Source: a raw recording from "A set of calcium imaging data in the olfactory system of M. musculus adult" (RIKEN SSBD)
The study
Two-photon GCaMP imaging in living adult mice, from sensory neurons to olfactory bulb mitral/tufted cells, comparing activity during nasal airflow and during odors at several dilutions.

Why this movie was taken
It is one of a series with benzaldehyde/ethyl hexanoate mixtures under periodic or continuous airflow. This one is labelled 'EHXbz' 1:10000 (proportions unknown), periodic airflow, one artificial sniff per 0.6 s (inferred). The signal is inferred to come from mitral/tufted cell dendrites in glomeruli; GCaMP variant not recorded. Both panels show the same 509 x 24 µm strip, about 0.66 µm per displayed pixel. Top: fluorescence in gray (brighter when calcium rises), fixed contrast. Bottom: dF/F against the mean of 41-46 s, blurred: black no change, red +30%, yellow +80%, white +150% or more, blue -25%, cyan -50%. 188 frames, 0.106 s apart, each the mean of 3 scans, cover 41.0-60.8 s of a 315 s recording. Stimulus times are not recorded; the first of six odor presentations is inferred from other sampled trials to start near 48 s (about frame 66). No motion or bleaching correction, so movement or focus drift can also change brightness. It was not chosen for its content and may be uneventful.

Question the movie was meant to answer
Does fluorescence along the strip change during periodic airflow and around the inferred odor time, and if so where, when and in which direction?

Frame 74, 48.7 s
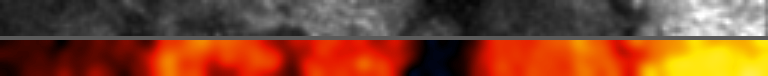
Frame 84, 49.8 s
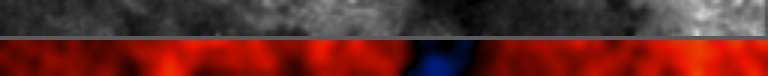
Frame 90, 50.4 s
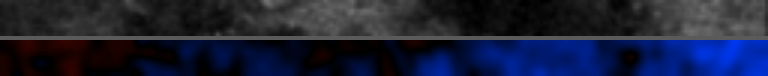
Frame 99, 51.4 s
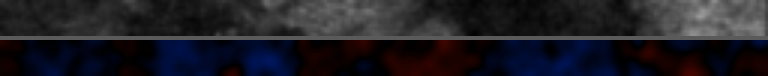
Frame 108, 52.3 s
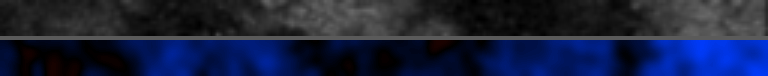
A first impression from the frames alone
Within regions, the lasting post-odor loss seems to follow the local odor response. In the dim region odor drives an arch with two hot spots, one at each side, and a weaker centre at 48.7, 48.8 and 49.5 s. After odor the deepest and most persistent deficits often lie at about the same two places, for example at 53.4, 53.5 and 57.1 s, with one side still low at 60.2 and 60.8 s. The narrow border beside the end glomerulus responds less than the tissue on either side and is nearly spared at 50.5, 52.3 and 53.4 s. A match on a scale of a few tens of micrometres would point to an aftereffect confined to the driven dendrites or their axon terminals, such as presynaptic inhibition. Two other readings remain: low resting fluorescence enlarges dF/F of both signs, and local blood flow after activity could absorb light. This is a visual comparison, not a measured correlation.

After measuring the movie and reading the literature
Post-odor dimming mirrors odor response within some glomeruli
In three of three recordings of one strip of mouse olfactory bulb, a patch that dims for about ten seconds after a one-second odor repeats the fine layout of its odor response, probably because both show where active dendrites lie, while a neighbouring patch driven at least as hard barely dims.

Several tests needed for the reader's mechanism could not be run: there is no calcium-insensitive channel, no focus measurement, no odor-free trial and only the first of six presentations. All three movies show one strip, probably in one mouse.

The strip crosses patches of mitral/tufted dendrite that are probably separate glomeruli. A burst of about one second drives most of them, and some then sit below their pre-odor level to the end of the movie, about 11 s later.

The observation holds where it was made. In the dim patch the map of loss matches the map of the odor burst in 3 of 3 movies (r=0.73, 0.77, 0.62; shuffled 95% limits 0.42, 0.44, 0.38). The smoothing is shared by the shuffles, so it does not produce the match. Two side spots lose more than the centre in 2 of 3; under continuous flow they do not. The border beside the end glomerulus loses less than its flanks in 3 of 3. With brightness removed the match is significant over the whole patch but not over its inner part alone.

The reading of an aftereffect tied to each driven dendrite is not established. Before odor, the rhythm driven by clean air already has nearly the same layout as the burst in 2 of 2 periodic movies. Removing it abolishes the match in the main dim patch (-0.00) but not in movie 10 (0.73). Removing another movie's rhythm map leaves 0.21-0.53 in 6 of 6 comparisons. That map is noisy, and correcting for its noise by hand leaves about 0.13, 0.15 and 0.35 in the dim patch. I therefore favour, at about 60%, a common map of active dendrite plus a glomerulus-wide fall in ongoing activity, and leave about 18% for a finer effect.

Drive alone does not set the loss. The neighbour at columns 97-137 responds at least as strongly, yet its loss per unit response is 0.032, 0.023 and 0.002 against 0.135, 0.174 and 0.090, with separate intervals in 3 of 3; in the last 3.8 s they separate in 2 of 3. With the edge of about 10 um, this argues against blood absorption and motion without excluding them.

Sniff-locked modulation in the dim patch also falls after odor in 2 of 2 periodic movies. Receptor adaptation, presynaptic inhibition and inhibition of output cells cannot be told apart.

The nearest paper opened, PMC13116878, describes glomerulus-specific basal activity that can fall. What remains is the fine match and the unequal loss of neighbours, in one strip. The source paper could not be read.

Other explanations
1. Subglomerular aftereffect proportional to local drive, about 18%. FOR: uncorrected partials positive in 6 of 6; 0.73 in movie 10 dim. AGAINST: -0.00 in main dim, noise-corrected values small, no consistent match in mid, left or end.
2. Low resting fluorescence, about 5%. FOR: offset is left in and narrow-window partials are not significant. AGAINST: raw-dF partials hold in columns 50-93 in 3 of 3 and brightness does not predict D/F.
3. Blood absorption, about 7%, untested. FOR: lasts seconds. AGAINST: the deficit is already near its deepest in the first seconds, ends within about 10 um and omits the equally active mid patch.
4. Focus drift or bleaching, about 7%. FOR: axial drift unmeasured. AGAINST: lateral shift about 0.1 um, mid and patch nearly stable, similar in 3 of 3.
5. Chance or smoothing, about 3%. FOR: smoothed null maps reach 0.46. AGAINST: shuffles p<0.001 in 3 of 3.

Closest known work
Nearest: PMC13116878 (opened, passages): stable glomerulus-specific basal activity, partly driven by airflow, that allows graded decreases. Same: tonic activity that can fall, glomerulus by glomerulus. Left as new: a pixel-level match of loss to response inside one glomerulus after a brief odor, and similarly driven neighbours with different loss.
PMC6597857 (opened): inhalation-linked suppression of M/T cells, also by clean air, dependent on baseline; somata, not a post-odor map.
PMC4585128 (opened, a check, no match to my search words): abstract reports habituation of M/T glomeruli after 30 s odor from reduced input; wide-field, later odor responses.
PMC5719977 (opened): mitral cell adaptation to backgrounds.
PMC4219419 (opened): fast tufted cell adaptation, cell level.
PMC11908152 (opened): suppression across M/T glomeruli; no post-odor match found.
PMC3610170 (opened), PMC8127944 (opened), PMC6175855 (opened): no such map found.
Only passages around search words were read.

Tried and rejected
Brightness and gradient regression: match survives in dim, not in end. Lateral motion: too small. Shuffled pre-odor null: rejected in 3 of 3. Volley as universal predictor: rejected by mid, though seven-region r=0.79-0.82. Sniff map as full explanation: not established; removes the match in main dim, not in movie 10 dim. My first report relied on 0.12 against 0.74 from sniff maps sharing frames with the baseline; a check adds other-movie maps and reliabilities. Projection and averaging: profiles average 12 rows, frames average 3 scans and the panels are smoothed, which inflates correlation between neighbouring pixels, but the shuffles carry the same smoothing and the within-column 2D match needs no row average. Blur makes the 10 um edge an upper limit and may mix patches at the border. The excerpt ends 11 s after the volley, so recovery is unseen.

